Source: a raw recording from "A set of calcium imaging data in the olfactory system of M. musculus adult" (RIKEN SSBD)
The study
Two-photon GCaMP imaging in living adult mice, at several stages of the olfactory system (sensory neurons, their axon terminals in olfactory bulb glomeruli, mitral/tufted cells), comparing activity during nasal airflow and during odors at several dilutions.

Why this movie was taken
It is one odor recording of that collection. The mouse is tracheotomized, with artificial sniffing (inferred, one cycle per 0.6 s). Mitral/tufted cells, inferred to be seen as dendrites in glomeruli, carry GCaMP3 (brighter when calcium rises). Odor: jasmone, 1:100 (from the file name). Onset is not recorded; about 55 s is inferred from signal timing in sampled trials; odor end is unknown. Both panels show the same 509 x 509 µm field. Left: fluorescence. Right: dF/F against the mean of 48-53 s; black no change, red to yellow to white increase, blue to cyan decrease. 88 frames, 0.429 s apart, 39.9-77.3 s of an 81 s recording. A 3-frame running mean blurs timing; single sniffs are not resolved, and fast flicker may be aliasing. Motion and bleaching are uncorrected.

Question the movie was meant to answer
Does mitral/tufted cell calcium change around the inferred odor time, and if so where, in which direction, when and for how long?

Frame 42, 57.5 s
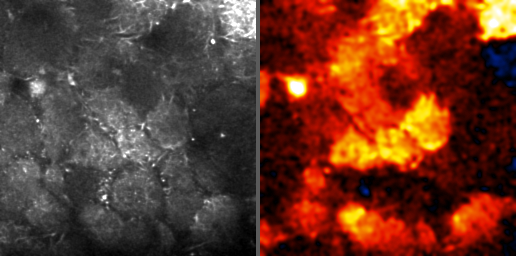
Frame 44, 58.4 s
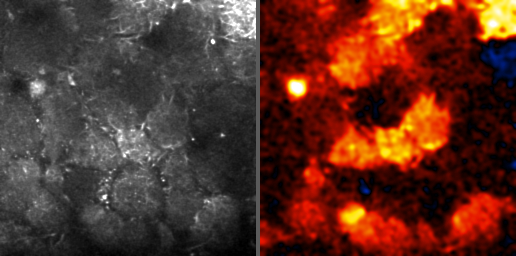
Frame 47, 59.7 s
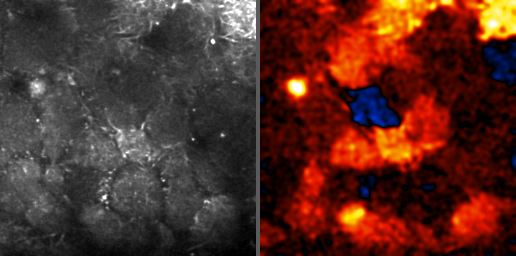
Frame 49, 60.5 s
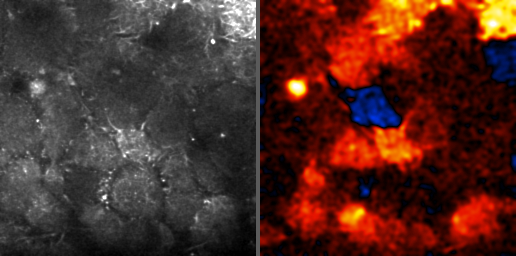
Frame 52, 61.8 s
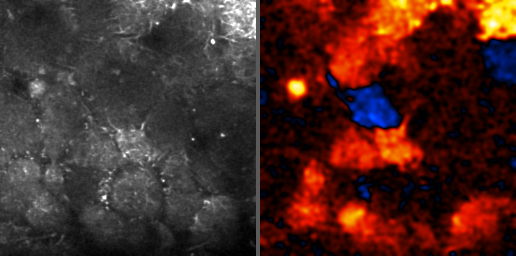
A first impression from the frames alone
First glomeruli to shut off are the last to return, as if ordered by sensitivity. Seen: the punctate and left-edge glomeruli shut off first (about 58-59 s) and show no return by 77.3 s. The right glomerulus shuts off later (rest by about 62 s) and reactivates from 70.0 s. The left pair member never shuts off and outlasts the general collapse. Established: many mitral/tufted glomeruli respond less above an optimal concentration, the sensitive ones most (PMC11908152). Inference: a single variable, receptor sensitivity to jasmone, could order these histories. The most sensitive neurons would enter block soonest and leave it only when residual odor is very low. This would make hysteresis in a decaying concentration the common cause of three apparently different response types. With only four glomeruli the ordering could be chance.

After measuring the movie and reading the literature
Some glomeruli silenced early by odor stay silent
In three recordings of one patch of mouse olfactory bulb, two clusters that fell silent first during a strong jasmone odor stayed silent afterwards, one silenced two seconds later switched back on and one that only dimmed stayed active, but most other dimmed areas did not stay active and odor sensitivity was never measured.

What decides the claim is missing: no threshold, sensory-terminal or odor measurement exists here. The two proxy tests I could run went mostly against it.

Seen. In 3 of 3 trials of one field, jasmone drives four named glomeruli into the same order of histories. In the main movie the central punctate and left-edge glomeruli peak near +0.9 dF/F at 56.7 s and lose three quarters of it by 58.0-58.3 s. The right one does so at 60.3 s. The left pair member dims to 28% of peak. Near 68 s the sustained glomeruli collapse. The left pair member stays active, the right one rises from 70.1 s to +0.37, and the first two show no return to the end of the file. Left-edge is the weakest case: in trial 3 it ends only 2.9 SD below baseline. Its rank against the punctate one is not resolved. Movement, saturation and bleaching do not explain the pattern. Averaging limits timing to about 0.4 s, and dF/F makes the depth of 'blue' depend on baseline, but absolute fluorescence shows the same drop to a constant floor.

That floor suggests lost resting activity. Resting level falls across trials in both early glomeruli (12%, 25%), but also in the right, left and middle ones (12%, 9%, 7%), so poor recovery is not special to them. The left pair member's rebound is graded with its depth of shut-down over three trials (+0.29, +0.12, -0.03), the best hint that depth and return are linked.

Does sensitivity order them? Onset time is a proxy. The punctate glomerulus is earliest or tied, as predicted. The right and left-edge ones rise later than the left pair member in all trials, opposite to prediction, though by only 0.05-0.18 s. In an automatic segmentation, 10 of 27 units adapt partly during odor; the rule expects activity afterwards, yet 1 of 10 shows it. Some of the other nine may be scattered light. With a tie, four glomeruli give this order by chance 1 time in 12.

The nearest paper I opened, PMC11908152, shows that more sensitive mitral/tufted glomeruli lose more response at high dose, but assigns it to inhibition and denies rapid adaptation. PMC4585128 reports minutes-long, probably peripheral recovery. New here is only the repeated coexistence of these histories in one field. The source text was unavailable.

Verdict: the observation holds for four glomeruli in one animal. High-dose adaptation or block with unit-specific recovery is my preferred, untested cause. The single-sensitivity explanation is not supported, about 15%.

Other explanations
1. Circuit inhibition with release at offset, about 30% as main cause. For: PMC11908152 attributes falling responses to inhibition; the middle pair member, sustained during odor, goes -0.09 to -0.14 after it, while its neighbour rises. Against: P shows no recovery for 9 s after neighbours collapse; P and left-edge share a history about 215 µm apart.
2. Unit-specific recovery unrelated to sensitivity (receptor kinetics, odor retained in mucus, airflow-driven resting activity): overlaps the best explanation. For: onset and count tests above. Against: graded left-pair rebound.
3. Decaying odor at the nose sampled by different thresholds: needed by the reader's reading. The right glomerulus is flat or still slowly rising at 73-77 s, giving no sign of a passing concentration, but odor was not monitored.
4. Chance: with P and left-edge tied, four glomeruli give this ranking 1 time in 12; trial repeats do not reduce that.
5. Artefact, under 3% for the four traces. Display and averaging: dF/F division turns a lower baseline into less 'blue', so depth in percent is display-dependent; absolute fluorescence shows the same drop and return. The 3-frame mean blurs times by about 0.4 s, so only the ~2.2-2.5 s P-to-right gap is secure; onset differences of 0.05-0.2 s also rest on an assumed top-to-bottom scan. Shift is 0.25 px or less, saturation <0.4%, background stable within 2%.
6. Light from out-of-focus neighbours could explain some of the 9 weak partly adapting units, so they weigh against the rule only moderately.

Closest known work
Nearest opened: PMC11908152 (passages). Mouse mitral/tufted glomeruli; responses that rise then fall with concentration are common, and more sensitive glomeruli fall more. Differs: odor-period amplitude only, explained by inhibition, and it says the fall is not rapid adaptation, so it does not support the reader's block.
PMC4585128 (passages opened): 30 s odor reduces later responses, recovery by about 6 min, attributed to sensory neurons. Same: slow recovery. Differs: no silencing or reactivation.
PMC6666444, Lecoq 2009 (could not be opened): known here only through PMC4585128, which cites fast, peripheral adaptation at high concentration in anesthetized rats.
PMC8474650 (passages opened): output adapts to repeated odor while input stays stable. Differs: bulbar origin.
PMC8059884 (passages opened): transient, prolonged and suppressive glutamate inputs match mitral/tufted calcium. Differs: no shut-off/return order.
PMC6397952 (passages opened): cells that respond to concentration decrements. Differs: single-sniff scale, no prior silencing.
Left as new: only that, in one field, full silencing, delayed reactivation and partial shut-down with persistence coexist and repeat in the same order over three trials.

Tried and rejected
- Across-trial test: as the right glomerulus shuts later (25% at 60.07, 60.26, 60.80 s) its return also moves later (+0.1 at 69.97, 70.08, 70.20 s), opposite to the rule; weak, because trial 3 onset is about 0.25 s late.
- Pixel correlation of shut-off time and late level (rho 0.35, 0.53, 0.63): rejected, pixels are not independent; replaced by unit counts.
- My first statement that the left pair rebounds only in trial 1 was wrong: it rebounds in trials 1 and 2.
- Ring glomerulus onset: early but small and noisy (tile SD up to 0.27 s), not used as evidence.
- Top-right neighbour excluded: drifts about 6% per 10 s before odor. Spot ROI replaced by a small disc.
- Threshold and terminal tests: no such movies.

